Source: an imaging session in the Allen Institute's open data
# Same picture, different cells: how small eye movements reshuffle a sparse code in mouse visual cortex

A mouse faces a photograph it has known for weeks. The photograph flashes five times, and one neuron in its visual cortex answers every flash. Then the eye jumps about nine degrees sideways. That neuron falls silent, and another, silent until now, takes over. The eye jumps back and the two swap again. The screen has shown the same photograph throughout.

This case was unusually clean, but such switching was common. Very few cells answered any one picture, and for most of them the answer depended on where the eye happened to rest. Part of what looked like unreliable firing, and in a few cells more than half, followed the eye. One cell was a striking exception: it marked the disappearance of one picture on 588 of 592 occasions, wherever the mouse was looking.

## The circuit and the experiment

The cells are 143 excitatory neurons in layer 2/3 of the primary visual cortex, 175 micrometres deep, in a patch about 350 by 400 micrometres. Neurons in this layer combine input from layer 4 with local excitation, strong inhibition and feedback, and send the result to higher visual areas. Each looks at a small region of the retina, its receptive field.

The neurons made the calcium indicator GCaMP6f, which brightens when a cell fires, and were imaged 31 times a second. Below, a response is a percentage rise in brightness, an event is a distinct calcium transient, and activity is the summed size of events. Events mostly reflect bursts. Under comparable imaging conditions, often fewer than one in ten isolated spikes is detected (Huang and colleagues, eLife, 2021), so a silent cell here may still fire single spikes.

The mouse, a four-month-old female, had learned to lick for water when one picture changed to another. She had seen the same eight photographs in 15 earlier sessions. This was her first passive session, with the spout withdrawn and nothing to earn. For an hour, a picture appeared for a quarter of a second every three quarters of a second. It changed identity 359 times, and 200 flashes were omitted. Five minutes of grey screen came before and after, followed by ten showings of a 30-second movie. The earliest responses came about 50 milliseconds after picture onset.

Her head was fixed, but she ran on a disc for about a fifth of the hour and made 347 saccades, or rapid eye jumps. These were mainly horizontal, with a median size of about 6°, and the eye spent nine tenths of the time within 5° of its central position. All angles rest on an assumed camera scale and are approximate.

## A few cells speak for each picture

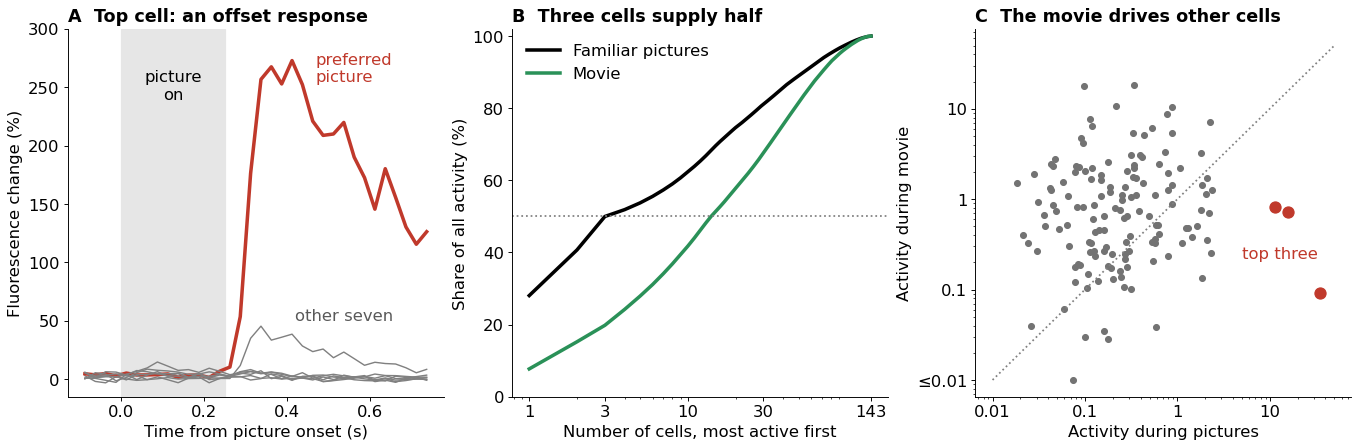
**1. Three cells supplied half of the activity.** A typical flash was followed by an event in just two of the 143 cells, and 21% of flashes by none. The median cell produced 0.8 events a minute, against 0.2 on the grey screen. Forty cells (28%) had a consistent response averaging at least 2%, and 33 of them had it for only one picture. Counting even the faintest consistent responses raised the total to at least 70 cells.

Events were very unequal. The median event was a 26% rise in brightness, but the largest tenth made up 49% of all activity. Three cells produced 50% of the total, and the quieter half of the population 6% (panel B). The indicator probably exaggerates this inequality by favouring bursts. Counted without regard to size, the three cells' share was about a quarter.

The top cell alone gave 28%. It stayed quiet while its preferred picture was on the screen and fired about 70 milliseconds after the picture vanished, roughly quadrupling in brightness (panel A shows first flashes after a change). This is the cell that responded 588 times out of 592, and it did not weaken over the hour. Its second-best picture drove it on 30% of flashes and the other six on 6% or fewer. The second most active cell also fired at picture offset. Together they produced 84% of the activity just after offset, so a prominent offset peak in the cells' average activity was really the work of two neurons.

The probable mechanism is simple. When a picture gives way to grey, its dark parts brighten and its bright parts darken. A cell that is held down by a pattern receives its ideal stimulus when that pattern is removed, perhaps helped by a rebound from inhibition. The general sparseness matches other work: Yoshida and Ohki (Nature Communications, 2020) found that about 2% of neurons respond to a given natural image.

**2. The dominant cells were not simply excitable cells.** During the movie, the three leaders fell from 50% of all activity to 0.7% (panel C). The top cell, which had averaged 19 events a minute, produced one event in five minutes. Meanwhile 102 of the 143 cells became more active, the median rate rose to 2.0 events a minute, and it took 15 cells to supply half the activity. The population's rate roughly doubled even when only periods of stillness late in the session were compared.

A cell's rank during the pictures said almost nothing about its rank during the movie. The correlation was 0.10, whereas ranks agreed well between the two halves of the picture hour (0.79) and of the movie (0.72). The quiet majority was therefore capable of firing, and dominance probably reflects a close match between a receptive field and a stimulus. Experience may have contributed, since excitatory cells are more selective for familiar than for new pictures in this task (Garrett and colleagues, eLife, 2020). This session cannot tell, because the movie differed in motion and variety as well as in familiarity.

## The eye chooses which cells answer

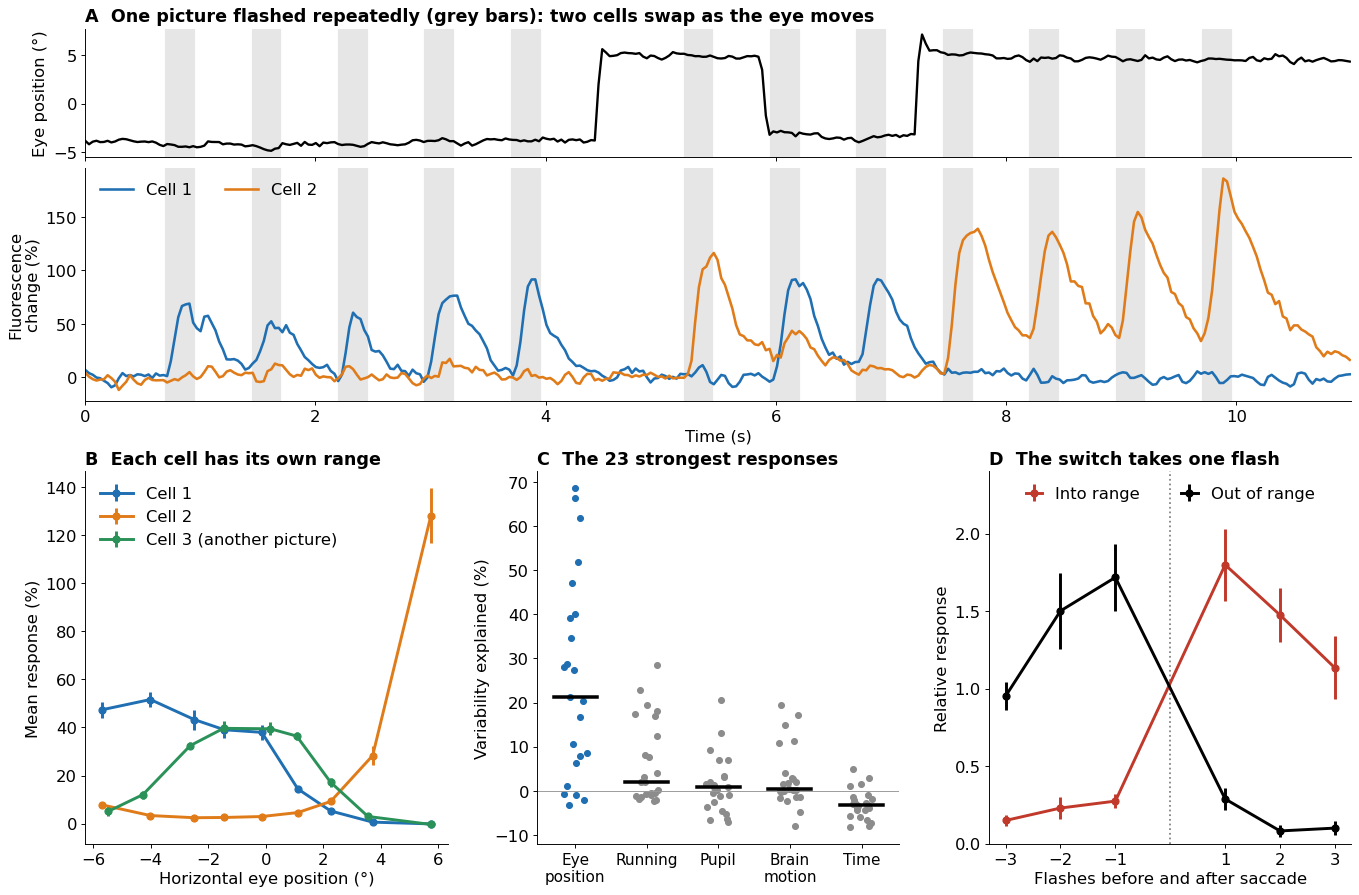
**3. A few degrees of gaze switched responses on and off.** Panel A shows the opening example, in which one flash was omitted and the mouse started running after the second swap. The 40 responsive cells formed 51 pairings of a cell with a picture. In 35 of these, involving 31 cells, horizontal eye position predicted the size of the response on trials not used to make the prediction. Some cells responded only with the eye to one side, some only with it to the other, and some within a central window (panel B). The edges could be steep. Cell 1 in the figure dropped from a response of nearly 40% to about 5% over little more than 2°.

Among the 23 strongest pairings, those averaging over 5%, eye position explained a median 21% of the flash-to-flash variability (about half that for events alone), and up to 69%. Running explained a median 2%, pupil size 1%, and brain motion and elapsed time also little (panel C). Across all 51 pairings, including weak and noisy ones, the median for eye position was 7%.

Saccades in the middle of a run of identical pictures provided a natural experiment. Where a cell's behaviour at other times predicted a large change, the response went the predicted way in 84% of 631 cases, drawn from 196 saccades. In these cases it rose about sixfold on the very next flash when the eye moved into the cell's favoured range, and fell by a similar factor when it moved out (panel D).

Saccades often accompanied body movement, but movement did not account for the effect. It survived in 34 of the 35 pairings after allowing for running, pupil size, sideways brain motion, time and repetition, and it persisted while the mouse stood still (median 16% for the strongest pairings). It was typically absent from the glow of the surrounding tissue, and from the same cells during pictures they did not prefer.

These cells do not seem to signal eye position as such. Once the picture was known, the population's response accounted for 51% of the variation in eye position. But a rule learned from seven pictures failed on the eighth, and activity on the grey screen predicted nothing. The probable explanation is that the eye slides the picture across each receptive field. A shift of a few degrees can carry an edge from an excitatory zone into a suppressive one, and a high firing threshold turns that graded change into a switch. Receptive fields were not mapped, so this remains an inference. Nor did every cell behave this way. The top cell followed running more than gaze: while the mouse stood still, its response varied only about 1.3-fold with eye position, perhaps because it was viewing a broad region of its picture.

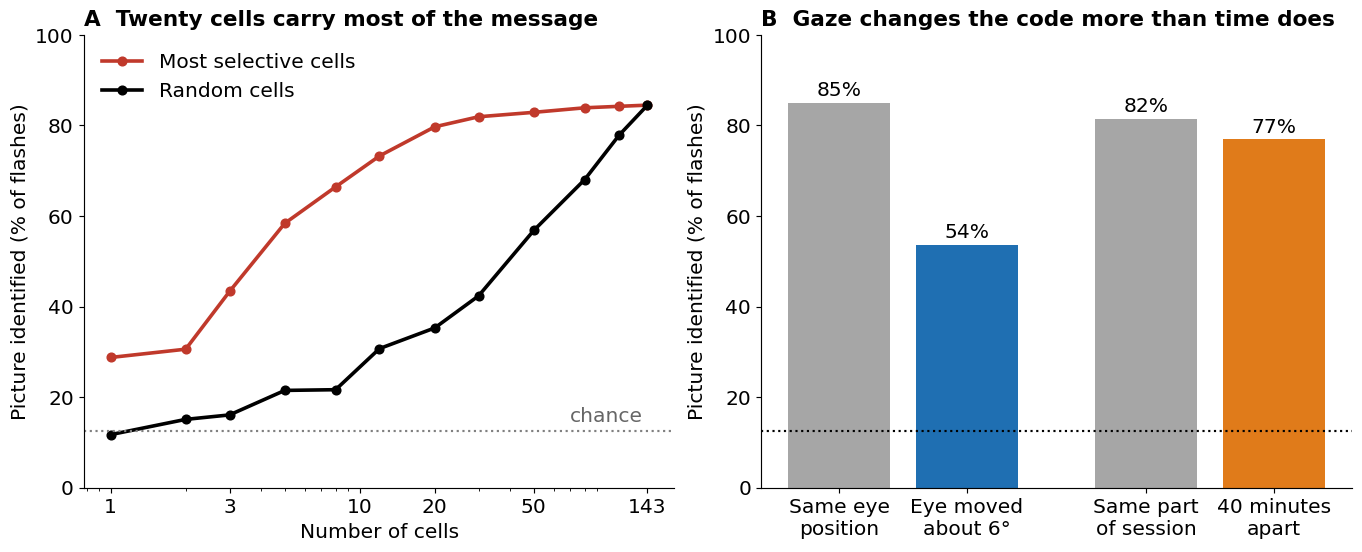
**4. Twenty cells were enough to name the picture, but the code shifted with gaze.** A weighted sum of all the cells' responses identified the picture on 84% of single flashes (65% from events alone), where chance is 12.5%. The five most selective cells reached 58% and the best twenty 80%. Twenty random cells managed only 35%, and it took about 110 to approach the selected twenty (panel A). Without the best twenty, accuracy fell to 43%. The three loudest cells were among the most selective, yet without them it was still 80%, because quieter cells signalled the same pictures.

A readout learned with the eye to one side scored 85% at that position and 54%, still four times chance, with the eye about 6° away (panel B). A similar drop, from 79% to 50%, occurred when the mouse was still. Time mattered far less: exchanging the first and last twenty minutes lowered accuracy only from 82% to 77%. A shift the size of one ordinary saccade thus altered the code more than forty minutes of viewing did.

The information was not lost, since the 84% above came from a single readout that had experienced all eye positions. A downstream neuron could recognise the picture by pooling the cells that take turns representing it. Whether higher areas in this mouse learned to do so is a guess.

**5. Cells that seemed to compete were preferring different views.** Across the whole population, shared fluctuations from flash to flash were tiny once the surrounding glow was removed. The mean correlation was about 0.02 for cells 20 to 50 micrometres apart and about 0.01 beyond 100 micrometres. Similarity of picture preference showed no clear trend with distance, in keeping with the intermingled layout known from rodent visual cortex.

Among 167 pairs that answered the same picture, however, 13 were clearly opposed, with a mean correlation of −0.24. When one cell responded strongly, the other tended not to. This could be mistaken for mutual inhibition. Allowing for eye position brought their mean correlation to zero, whereas allowing for running and pupil size left it intact.

Positive correlations were harder to explain away. In the 33 clearly positive pairs, the mean fell only from 0.31 to 0.22 after allowing for gaze, running and pupil size together. The second and third most active cells, 220 micrometres apart and fond of the same picture, had a correlation of 0.68, and kept 0.44 under the most generous allowance for behaviour. Such cells may share input or belong to one recurrent group, although unmeasured details of gaze or arousal could also contribute.

## What turns the population up

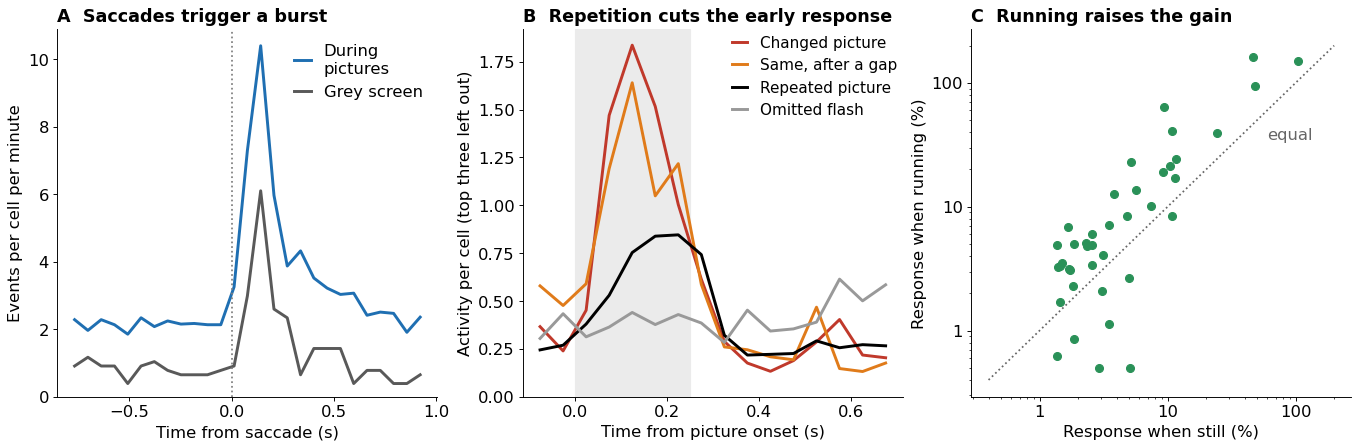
**6. A saccade recruited more cells than a picture change did.** Between 30 and 230 milliseconds after a saccade, the event rate rose from 2.1 to 7.3 per cell per minute (panel A). In the same interval after a repeated picture it was 1.8, and after a changed picture 3.6. These brief moments after saccades filled 2% of the hour and held 10% of its events. Even so, the burst was sparse, at about four events in the whole population per saccade. Fifteen cells distinguished the two directions of movement, but only a handful did so with no picture on the screen.

The burst was at least as large when the mouse was not running. Moments with equal running speed and brain motion but no saccade had a rate of only 1.7. The burst was largest when the saccade coincided with a picture (11.3), as expected when an image sweeps across the retina. Yet it also followed the 50 saccades made on the plain grey screen, where the rate rose from 0.8 to 3.6.

Miura and Scanziani (Nature, 2022) showed that mouse visual cortex receives a non-visual, direction-specific saccade signal from the pulvinar nucleus of the thalamus. That input is a plausible source of the grey-screen burst. Here the burst followed the movement, however, and the edges of the screen also moved on the retina, so a visual origin cannot be excluded.

**7. Repetition halved the early part of the response.** Leaving aside the three dominant cells, a changed picture evoked 2.2 times as much activity in the first 200 milliseconds as a much-repeated one (95% interval 1.9 to 2.5; panel B). Ten cells supplied about two thirds of the extra. Measured as brightness in the responsive cells, the ratio was 1.5. Later activity was no larger, and the early advantage was gone by the second flash. The three dominant cells, which fired mostly late, showed no preference for change (ratio 1.0), so over all cells and the whole response the ratio was only 1.2.

The enhancement needed neither reward nor action. It was present when the mouse was still, and changes did not alter her running or saccade rate. Much of it did not even need a new picture. After one omitted flash, which lengthened the grey interval from 0.5 to 1.25 seconds, the same old picture evoked 1.8 times the usual early activity.

The omission itself did little. The event rate was 0.9 per cell per minute just before the missing flash and 1.0 when its response was due, and no cell showed a consistent rise. A later drift up to 1.3 was too weak to be certain. Electrical recordings in this task likewise show a gradual ramp in visual cortex, with no distinct omission response (Nitzan and Buzsáki, Science Advances, 2025).

The simplest mechanism is fast adaptation, such as depression of the synapses that carry the first wave of input, which sets in after one flash and largely recovers in about a second. Adaptation of this kind would make changes stand out without any explicit prediction. A contribution from surprise remains possible, because a flash after an omission is also unusual.

**8. Running nearly doubled responses at the same eye position.** The eye sat about 2° to one side during running, so an apparent effect of running could have been another effect of gaze. It was not. At matched eye positions, 32 of the 40 responsive cells answered their best picture more strongly during running, by a median factor of 1.9 across all 40 (panel C). Events, which are less easily mimicked by brain motion, showed a similar gain. The picture could be identified on 91% of running flashes and 82% of still ones. Running explained little of the overall variability in most cells, probably because it occupied a small part of the hour and gain cannot help a cell whose feature is out of view.

Increased gain during locomotion is well established. It is often attributed to VIP interneurons releasing excitatory cells from inhibition, although several inhibitory classes become more active during running, which complicates that account (Pakan and colleagues, eLife, 2016). No interneurons were recorded here, and running cannot be cleanly separated from the arousal that comes with it.

## What this patch of cortex does

In this one mouse, on one day, the picture and the position of the eye together shaped which few cells responded. Recent history set the strength of the early response, running scaled responses up, and saccades added brief bursts. The exact fractions belong to this patch and these eight photographs, and the cells counted are those active enough to be found.

After 15 sessions with the same pictures, most responsive neurons were still tied to a particular view of them. If the mouse recognises a picture as the same across her own eye movements, that stability probably comes from combining many such neurons, because few of them provide it alone.

